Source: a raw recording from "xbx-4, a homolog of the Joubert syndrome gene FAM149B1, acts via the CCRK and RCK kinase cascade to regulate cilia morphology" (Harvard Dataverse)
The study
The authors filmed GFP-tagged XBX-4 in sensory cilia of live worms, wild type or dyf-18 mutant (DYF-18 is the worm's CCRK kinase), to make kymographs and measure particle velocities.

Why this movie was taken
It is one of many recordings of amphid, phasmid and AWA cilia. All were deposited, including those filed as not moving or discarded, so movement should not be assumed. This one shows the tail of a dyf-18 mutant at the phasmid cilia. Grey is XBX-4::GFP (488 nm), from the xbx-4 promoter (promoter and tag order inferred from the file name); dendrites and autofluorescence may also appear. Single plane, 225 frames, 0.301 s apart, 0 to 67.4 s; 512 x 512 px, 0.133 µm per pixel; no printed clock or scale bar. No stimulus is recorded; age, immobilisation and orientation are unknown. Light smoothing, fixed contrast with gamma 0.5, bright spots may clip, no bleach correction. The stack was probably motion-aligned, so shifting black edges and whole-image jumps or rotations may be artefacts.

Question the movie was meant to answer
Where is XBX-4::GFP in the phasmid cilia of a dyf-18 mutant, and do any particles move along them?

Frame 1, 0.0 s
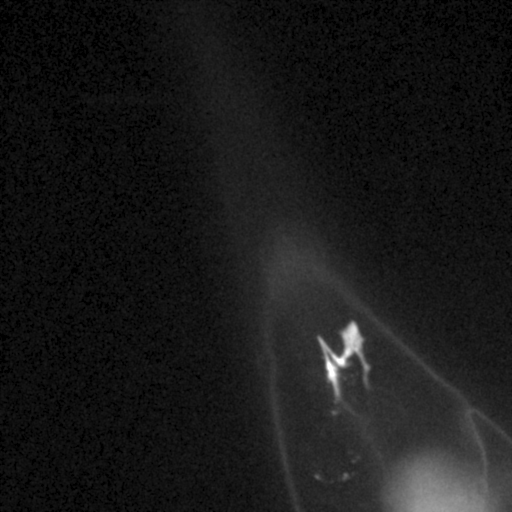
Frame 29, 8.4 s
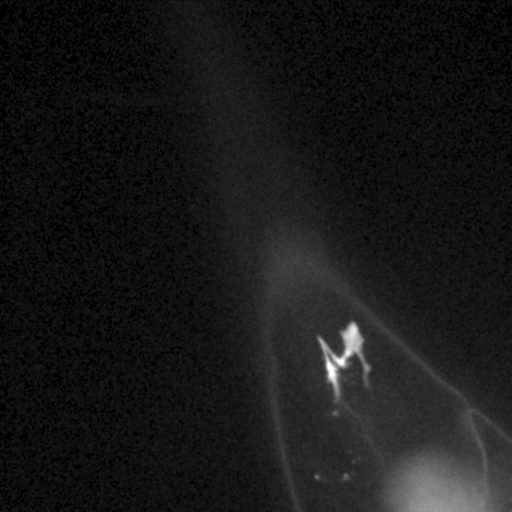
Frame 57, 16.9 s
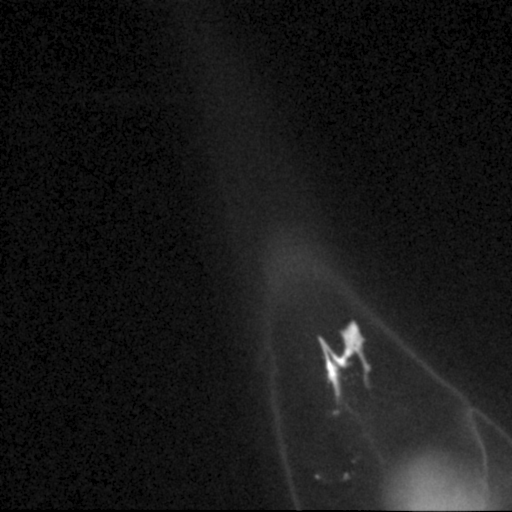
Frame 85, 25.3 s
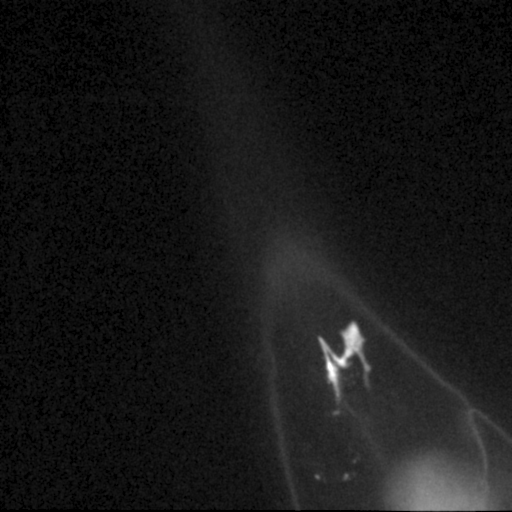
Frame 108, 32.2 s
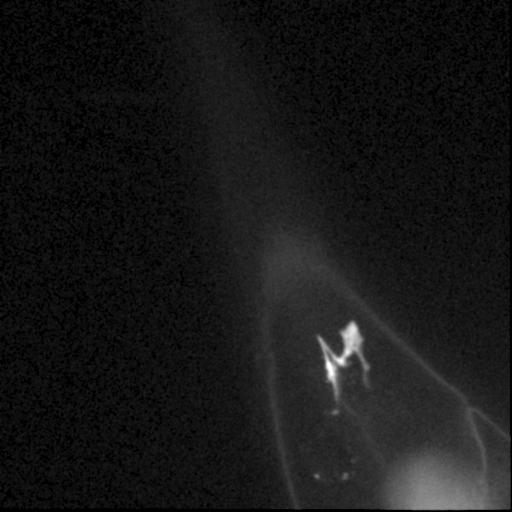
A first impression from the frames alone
XBX-4::GFP fills an angular, sheet-like ciliary expansion that lasts the whole movie. Frames: the expansion is about 2 to 2.5 µm wide, well above the 0.6 to 0.9 µm noted for focused wild-type shafts. It has pointed corners, uneven internal signal, and a shape that does not change over 67 s. Established: phasmid cilia are normally slender rods. Inference: a fluid-filled bulb should look rounded, so the corners suggest something holds the membrane out, such as splayed microtubules, a folded cilium, or a flattened membrane pressed against glia. If several axonemal bundles splay there, loss of DYF-18 may affect how microtubules stay bundled as well as cilium length.

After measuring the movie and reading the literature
Broad, angular swelling in one dyf-18 tail ending
In one mutant worm, one of two tail sensory endings carries a steady, unusually broad and angular patch of XBX-4, probably a swollen and kinked region near the base of the cilium, but its identity and cause were not tested.

The tests that would identify this structure could not be run: the deposit has one plane, one channel and no marker for ciliary base, membrane or microtubules. What follows is one patch, on one of two traced cilia, in one of four dyf-18 movies, and in none of two wild-type movies.

Two phasmid endings meet at a shared posterior tip. One is ordinary. The other bends sharply, opens into a broad angular patch and leaves as a thin beaded limb. The patch is real: 2.2-2.4 µm at half maximum, with its limb 0.66-0.86 µm wide. In 75 single frames the inscribed width is 2.05 ± 0.04 µm, so averaging did not create it. It is unclipped, with constant edge sharpness. The interior is only mildly uneven and the outline compact. Single-plane light can still superpose processes lying above one another.

The reader's inference, that corners imply splayed microtubules, does not follow: a soft ending pulled by thin processes or confined by glia also has corners (inference). The best guess is a swollen, kinked region at or just behind the ciliary base, at about even odds. On both cilia here the brightest point lies 4.3 µm from the tip, and in dyf-18_179 at 4.5-5.6 µm; the wider _179 cilium also broadens just behind it, more mildly (1.50 µm). But on this strand that point is the bend and the patch centre lies roughly 3 µm further on, so it is not simply the neighbour's bright segment enlarged. A bright middle with dimmer ends occurs in all eight traced cilia, wild type included, so it does not identify a base.

Overlapping processes remain possible. My first evidence, a sudden dimming of the right lobe, was mostly residual motion: after local registration it was 0.955, within placebo variation. The right lobe still fades more over the movie (0.66) than the left ridge (0.88), nearer the limb (0.73), unexplained. Even without the right lobe the patch is 1.66 µm wide.

No moving spot of about 7% of patch brightness at 0.66 µm/s was present on the path tested, although the real score slightly exceeded shuffles. Other movement is untested.

Whether dyf-18 loss causes this is unknown. Wild-type widths reach 1.46 µm and overlap the milder mutant ones. The source paper could not be opened, so it may show this. Of papers opened, the nearest is septin mutants with misoriented phasmid cilia; DYF-18 loss is known to lengthen cilia, and broad ciliary membranes are known in other neurons. It deserves a z-stack only if it recurs.

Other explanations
1) Overlap or fold of ordinary-width processes at different depths, about 0.25. The direct test did not support it: the apparent right-lobe step at frame 94 (0.84) fell to 0.955 after local registration, while its placebo steps were 1.06 and 1.00, so it was mainly residual motion (0.75 px). The left part alone (columns up to 356) is still 1.66 µm wide, and deconvolution separated no rods. For: whole-movie decay still differs after registration, right lobe 0.66, limb 0.73 and bead 0.62, against left ridge 0.88, apex 0.85 and neck 0.83; this is unexplained and fits, but does not prove, the limb lying along the right side. Single-plane light can superpose stacked processes.
2) Splayed microtubules or a wing-like flattened cilium, about 0.1. For: breadth, corners. No specific evidence: no tubulin channel, no resolved strands. Corners do not require microtubules.
3) Damaged or degenerating dendrite end, about 0.08. For: one animal, kink, bead on the limb. Against: no change in 67 s. Animal health unknown.
4) Round fluid-filled bulb, about 0.03. Against: angular, two-part outline; a bulb pressed by neighbours is not excluded.
5) Blur, clipping, averaging or alignment making the width, about 0.04. Against: present in single frames, unclipped, stable edges. Blur does widen other structures (wt_223 tip).

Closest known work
Nearest opened: PMC12632803 (passages). Septin mutants have truncated, misoriented, mispositioned phasmid cilia with misdirected dendrites, acting through glia. Same organ and kind of misplacement; gene differs and the passages read do not describe a broad patch. What is left as new is one broad angular XBX-4 patch on one dyf-18 ending.
PMC9391949 (opened): DYF-18/DYF-5 loss elongates cilia, partly through axonemal microtubule stability. Same gene; cells are ASH and AWA; no phasmid sheets in the text.
PMC6624019 (passages): AWC fans are flattened membrane around splayed microtubules; AWB cilia widen when signalling is reduced; TUB-1 variants sit in an expanded base domain. Similar shapes in other neurons and genes.
PMC8492061 (passages): cargo accumulates and buds at the periciliary compartment when IFT is disturbed. Related mechanism, other cargo.
PMC11217292 (passages): dyf-5 loss suppresses a hyperactive-kinesin cilium defect.
PMC3854969 (passages): phasmid transition zone about 1 µm, proximal ARL-13 domain about 3 µm; layout only.
PMC13126320 (passages): xbx-4 expressed in phasmid neurons; its loss alters AWA strongly, ASH slightly.
Not opened: PMC6482063, an id guessed from memory.

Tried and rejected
Depth step at frame 94 as evidence of two layers: withdrawn, it largely vanished after local registration.
Patch as the direct counterpart of the neighbour's bright segment: withdrawn, the brightest point is the bend.
Bright-middle order as a marker of the base: not discriminating, 8 of 8 cilia.
Deconvolution and ridge filter to split the patch into rods: no separable rods; mottle near the assumed PSF not interpreted.
Low solidity as angularity: 0.92, like controls.
First inscribed circles at fixed thresholds: replaced, neighbouring tissue merged in.
FWHM near crossing strands in dyf-18_179 and wt_222: discarded, ran into neighbours.
Eye-read kymographs: no clear tracks in patch or in the wild-type run, so uninformative; replaced by the injection test.

